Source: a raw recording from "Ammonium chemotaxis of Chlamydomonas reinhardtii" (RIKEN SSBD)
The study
A Petri dish assay of how this swimming green alga responds to ammonium. Wild-type strains, motility, phototaxis and ammonium-transport mutants and AGG1 transgenic lines were photographed over about a day.

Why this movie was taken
It is one of several recordings of CC-124, a lab wild type carrying agg1-, in the light. Six dishes are seen from above. Bottom row: agarose blocks at top and bottom; by the published protocol one holds 21 mM NH4Cl and one none, but which is which is not marked. Top row: no blocks, treatment unrecorded, possibly a parallel phototaxis assay under one-sided light. Differences between columns are unrecorded. The protocol gives ammonium-free liquid about 2 mm deep, 10^6 cells/ml and even white light. Green is the algae's own pigment and reflects local density, through movement or growth; single cells are not resolved. Frames 1, 2, 3, 6 and 9 are photos at 0.0 (setup, blocks added), 3.6, 5.1, 14.5 and 25.2 h; the others are black. About 300 µm/pixel (estimated). Dishes were cropped, rescaled and tiled; small shifts remain, and exposure, tint and glare vary.

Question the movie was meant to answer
Does the distribution of cells in each dish change over about 25 h, when and where, and does it differ between dishes with and without blocks?

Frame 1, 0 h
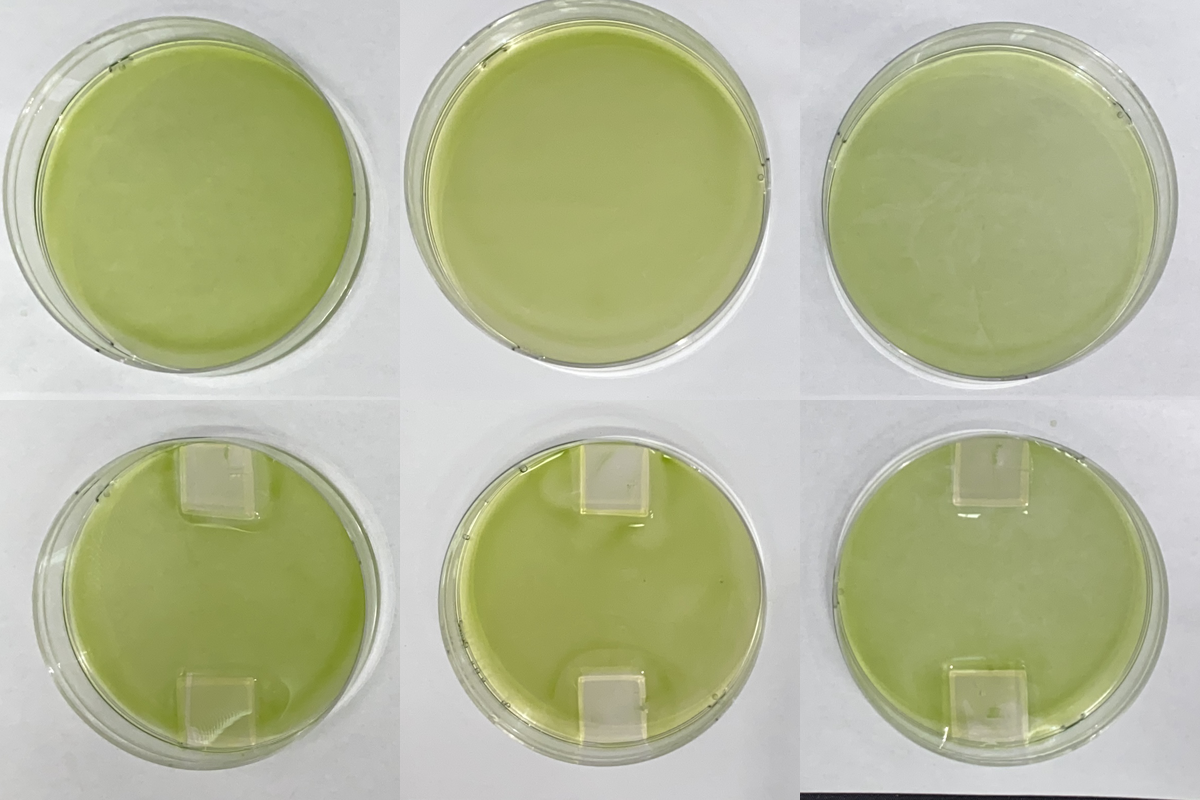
The algae start as a nearly even suspension, with no clear gathering at either agarose block. Each *Chlamydomonas* cell is a photosynthetic swimmer that pulls itself along with two flagella, and its chlorophyll makes crowded regions look darker. An eyespot and channelrhodopsins let the cell steer by light, and known work shows that it can also orient to ammonium, a preferred nitrogen source taken up by AMT transporters. CC-124 carries agg1-, an allele linked to altered phototaxis, so one-sided light could move these cells too.

The cells sit in ammonium-free liquid, so the ammonium block should become the only strong local source. Its gradient must spread by diffusion, probably several millimetres in a few hours and a couple of centimetres in a day, unless currents mix it. The assay asks whether cells steer along that gradient and accumulate, or simply grow better near the nitrogen.

For now, cells fill the open liquid in all six dishes, while the blocks are pale because the gel excludes them. The pale border along one side of the middle block dish and the faint halos around its blocks probably reflect liquid depth, meniscus or disturbance from placing the blocks. Colour differences between columns cannot be read as cell number, since exposure varies.

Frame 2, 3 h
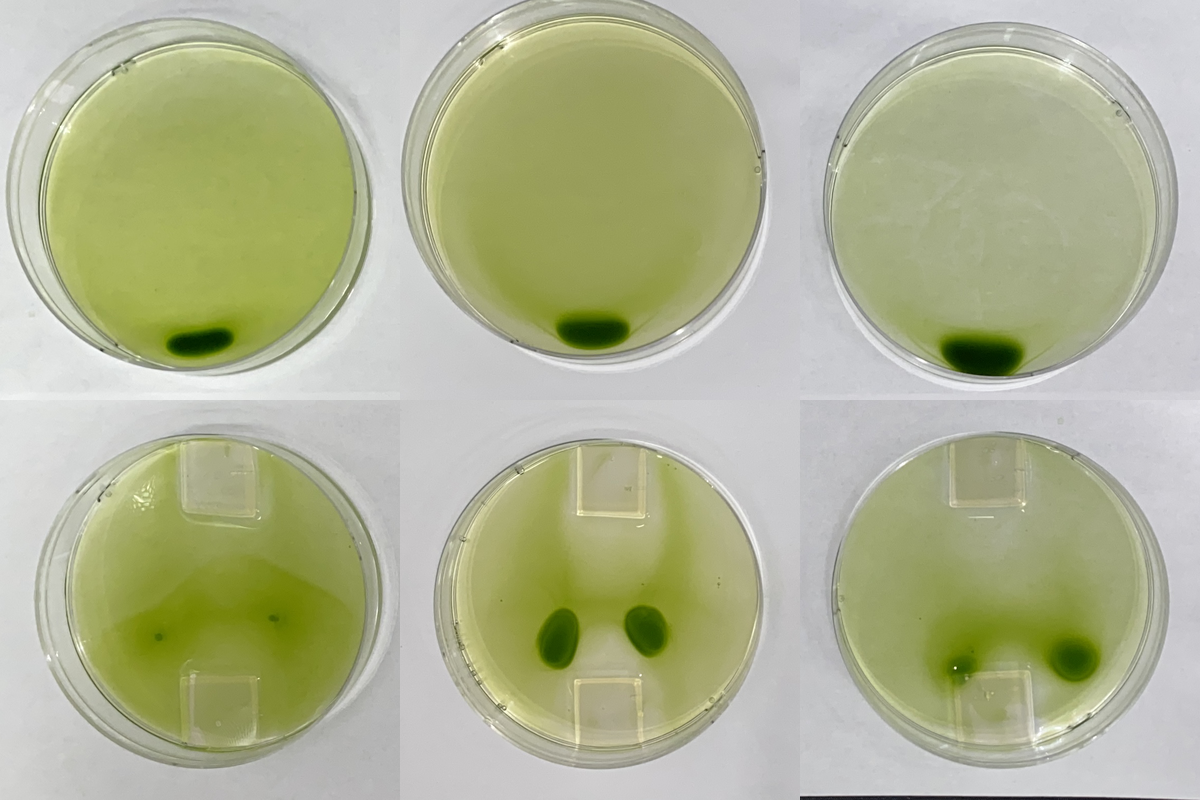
The algae have redistributed by swimming, and ammonium isn't needed to explain all of it. In each block-free dish, cells have packed into one dense patch near the same side of the rim. Many others are still suspended: the open liquid has paled broadly only in the right dish, and just along the far side in the left. Growth over 3.6 h could not concentrate cells this strongly in one place. The shared direction suggests phototaxis to one-sided light, and because CC-124 is known as a negatively phototactic strain (PMC8309459), these cells may be leaving the brighter side.

With blocks present, the cells gather farther from the rim, in two clusters ahead of or beside the lower block. In the middle dish these are compact, with streams trailing back past the upper block. In the left dish they are only small foci in a diffuse band, and in the right dish they are unequal. In the middle dish the liquid facing both blocks has thinned, so cells there are not simply collecting at an ammonium source; in the left dish the liquid just ahead of the lower block has not thinned. Ammonium may be weakening or redirecting phototaxis, but light bent by the gel, flow around it, or different lighting of the two rows could also split the crowd. Self-shading and bioconvection probably help hold the clusters together.

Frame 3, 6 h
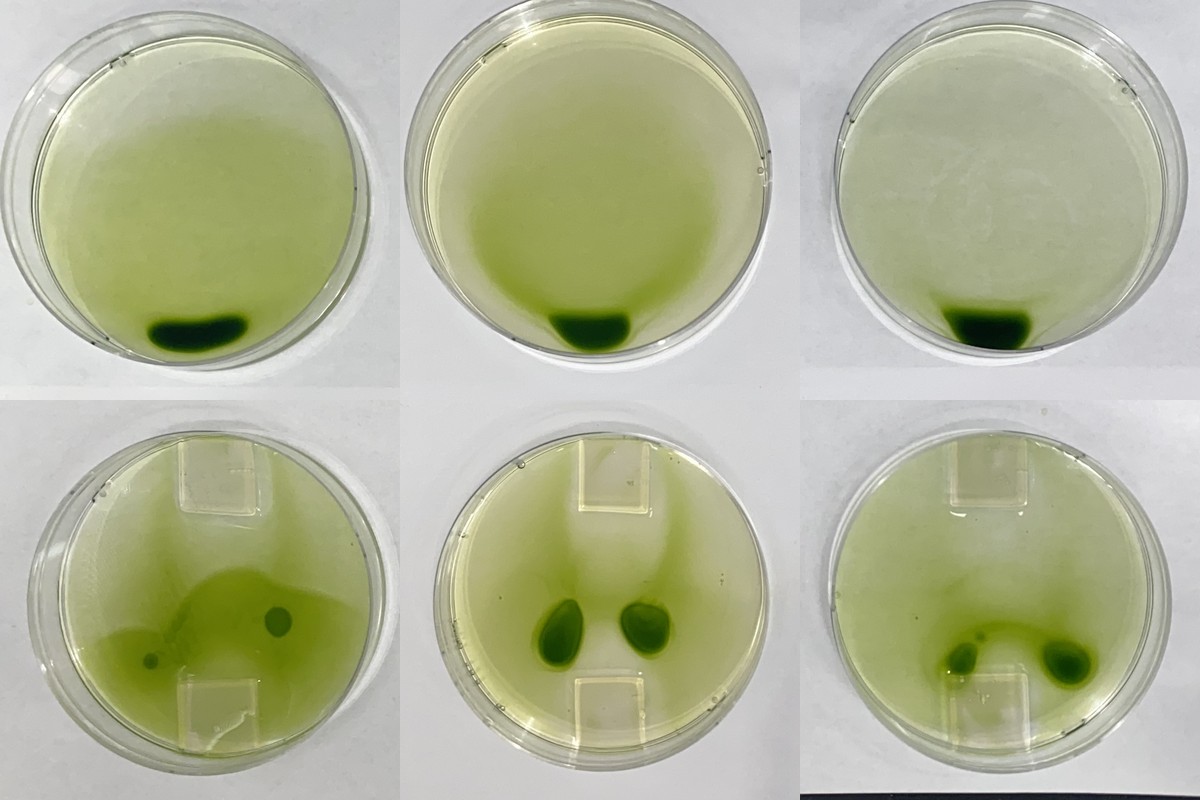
The algae keep swimming out of the dilute liquid into gatherings that already existed, so the pattern is being fed rather than replaced. In the block-free dishes, the left and middle suspensions now pull away from the far rim. The middle one narrows into a funnel toward its patch, as expected if phototactic cells all head the same way. The right dish had thinned earlier and changes less.

With blocks, the left dish is catching up: its two foci enlarge, streams appear beside the upper block, and the diffuse band gains a sharp, lobed rear edge facing the upper block. On one side that edge has drawn several millimetres toward the lower block; elsewhere it has moved less. It probably reflects collective flow of dense, cell-rich liquid, since independent swimmers should leave a softer boundary; one-sided light is known to drive such convection rolls in *Chlamydomonas* (PMC13014229). In the right dish the smaller cluster grows and a dense arc links the pair.

The middle dish's clusters grow by roughly a quarter but barely move toward either block or the rim, so something holds them in place over these 1.5 h. Opposing light and ammonium cues could do so, but so could light and flow shaped by the gel.

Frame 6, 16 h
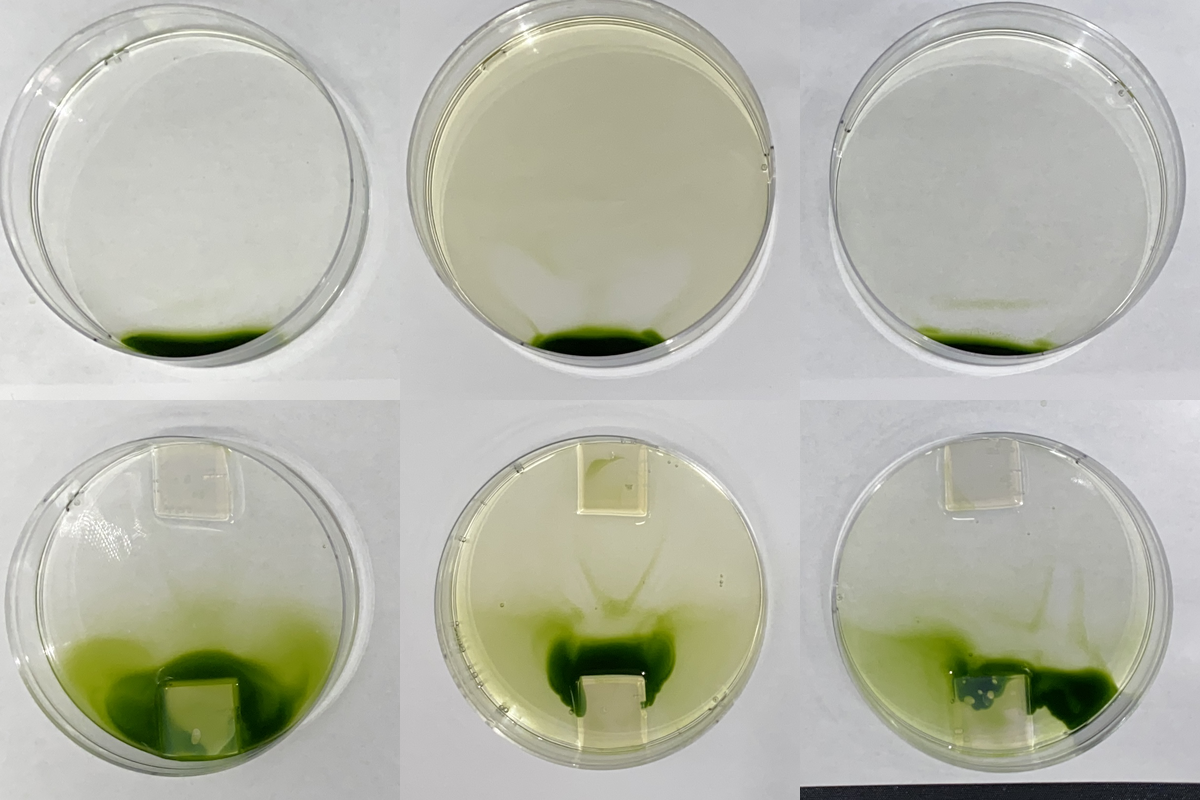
The algae have now left most of the open liquid, although several block dishes still hold dilute cells, and where they settle depends on the blocks. In the block-free dishes nearly all of them press into a dense strip about 5 to 8 mm wide along the same rim, leaving clear liquid behind, as sustained phototaxis would produce.

With blocks, the cells abandon the upper block and crowd the lower one. In the middle dish a horseshoe around that block's inner face and sides has replaced the two clusters, so whatever held them off the block was only temporary. The left dish has a broad dense collar and the right is lopsided; in both, some cells apparently lie over or under the gel, and diffuse shoulders remain.

Ammonium could by now have diffused about a centimetre, so attraction is plausible if the lower block holds it. But that block also lies on the side favoured without blocks. If both rows saw the same light, the gel could simply obstruct phototactic cells. The diffuse shoulders hint at late arrivals, weakened phototaxis or continued mixing. Growth may deepen the crowds but cannot clear the liquid.

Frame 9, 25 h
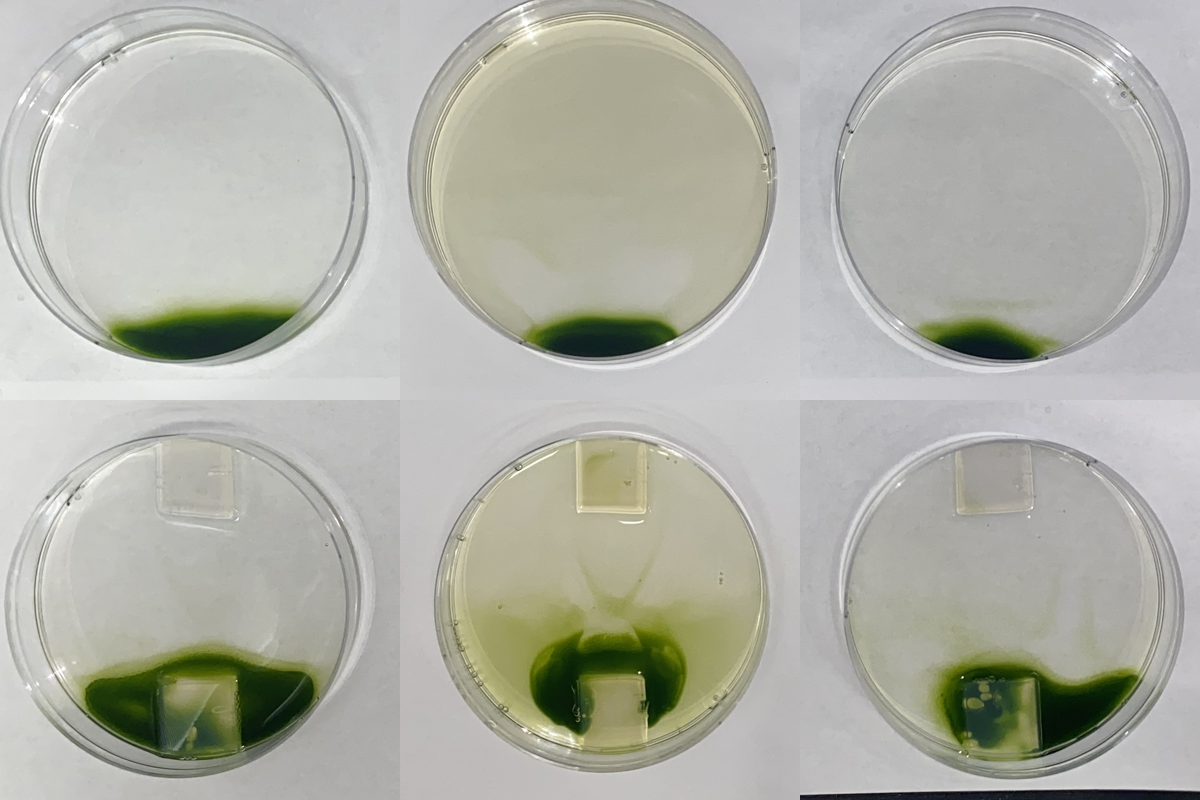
The algae are still gathering where dilute cells remained. In the left and right block dishes the diffuse shoulders have largely cleared while the crowds at the lower block gained sharper edges, so those shoulders were probably late arrivals. In the right dish cells now flank both sides of the block, as they already did in the left. More lie over or under the gel in both. The middle dish's horseshoe has swollen and extended along the block's flanks, and some haze remains. Its faint V-shaped trail has not moved, so those cells have probably settled or stuck rather than still swimming. The upper blocks stay deserted.

The block-free crowds stay on the same rim but now reach farther inward, by about half again in the middle dish and about twofold in the other two, the right one changing from a strip to a mound. Self-shading, weaker phototaxis or some growth could explain this.

The middle dish's crowd hugs the block's flanks rather than filling the nearby rim, which fits attraction to the block better than simple obstruction. The left and right dishes' crowds spread out to the rim, so light or the wall probably contributes. With the block's identity unmarked and on the favoured side, chemotaxis remains plausible but unproven.

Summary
*Chlamydomonas* cells swim with two flagella and steer by light through an eyespot and channelrhodopsins. Known work shows that they also steer toward ammonium. At 0 h they were spread nearly evenly. By 3.6 h cells in each block-free dish had built one dense patch near the same side of the rim, probably by phototaxis to uneven light, though many were still suspended. With blocks, cells instead formed paired gatherings away from the rim, compact in the middle dish but weak in the left. By 5.1 h cells were still feeding these gatherings, and the left population had a sharp, lobed rear edge facing the upper block. By 14.5 h the block-free cells lined the rim, while cells with blocks crowded the lower block and left the upper one deserted. By 25.2 h the crowds around the lower block had consolidated and the block-free ones reached farther inward. Swimming, perhaps helped by flow, explains the clearing; growth may have deepened the crowds. Ammonium spreading from a block could explain the slow shift, but light and gel could contribute.

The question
Yes, the distribution changes in every dish, and it differs with blocks. Without blocks, cells gather near one side of the rim by 3.6 h and stay there through 25.2 h. With blocks, they first form off-rim gatherings (3.6 and 5.1 h), then surround the lower block (14.5 and 25.2 h). The movie answers when, where and whether the dishes differ clearly, though five photos leave the transition between 5.1 and 14.5 h unseen. It answers the cause only partly. The lower block is unmarked and lies on the side favoured without blocks, and the top row may have been lit differently. In one sister recording of this strain (9/27/20) the crowds ended nearer the upper block, so the favoured end is not fixed; block positions are unmarked there too. Ammonium chemotaxis is plausible but unproven.

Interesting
1. Cells first gather in pairs off the axis between the blocks, in the middle dish with thinned liquid facing both (3.6 and 5.1 h). Paired or multiple off-axis clusters recur in both sister recordings with blocks, so this is unlikely to be chance. Gel may shadow or bend light, or cells may balance light against ammonium; the cause is uncertain. Test ammonium-free block pairs, swap positions and rotate the light.

2. The left dish's cells form a sharp, lobed rear edge at 5.1 h, with small foci inside it. This suggests bioconvection: dense, cell-rich liquid flowing collectively, which one-sided light can drive in this alga (PMC13014229). Confidence is moderate. Track beads from the side, and vary cell density, liquid depth and viscosity.

3. Block-free crowds broaden inward between 14.5 and 25.2 h, though cells have been in ammonium-free liquid for a day. In a sister recording (9/20/20) they widened little between 12 and 24 h, so this may not be general. Elsewhere, nitrogen starvation plus blue light yields gametes, which lose ammonium chemotaxis (PMC4844308); phototaxis may shift too. Growth, self-shading or settling could also act. The spread is clear here; the starvation idea is a guess. Count cells, test mating and phototaxis over time, and compare dishes given uniform ammonium.

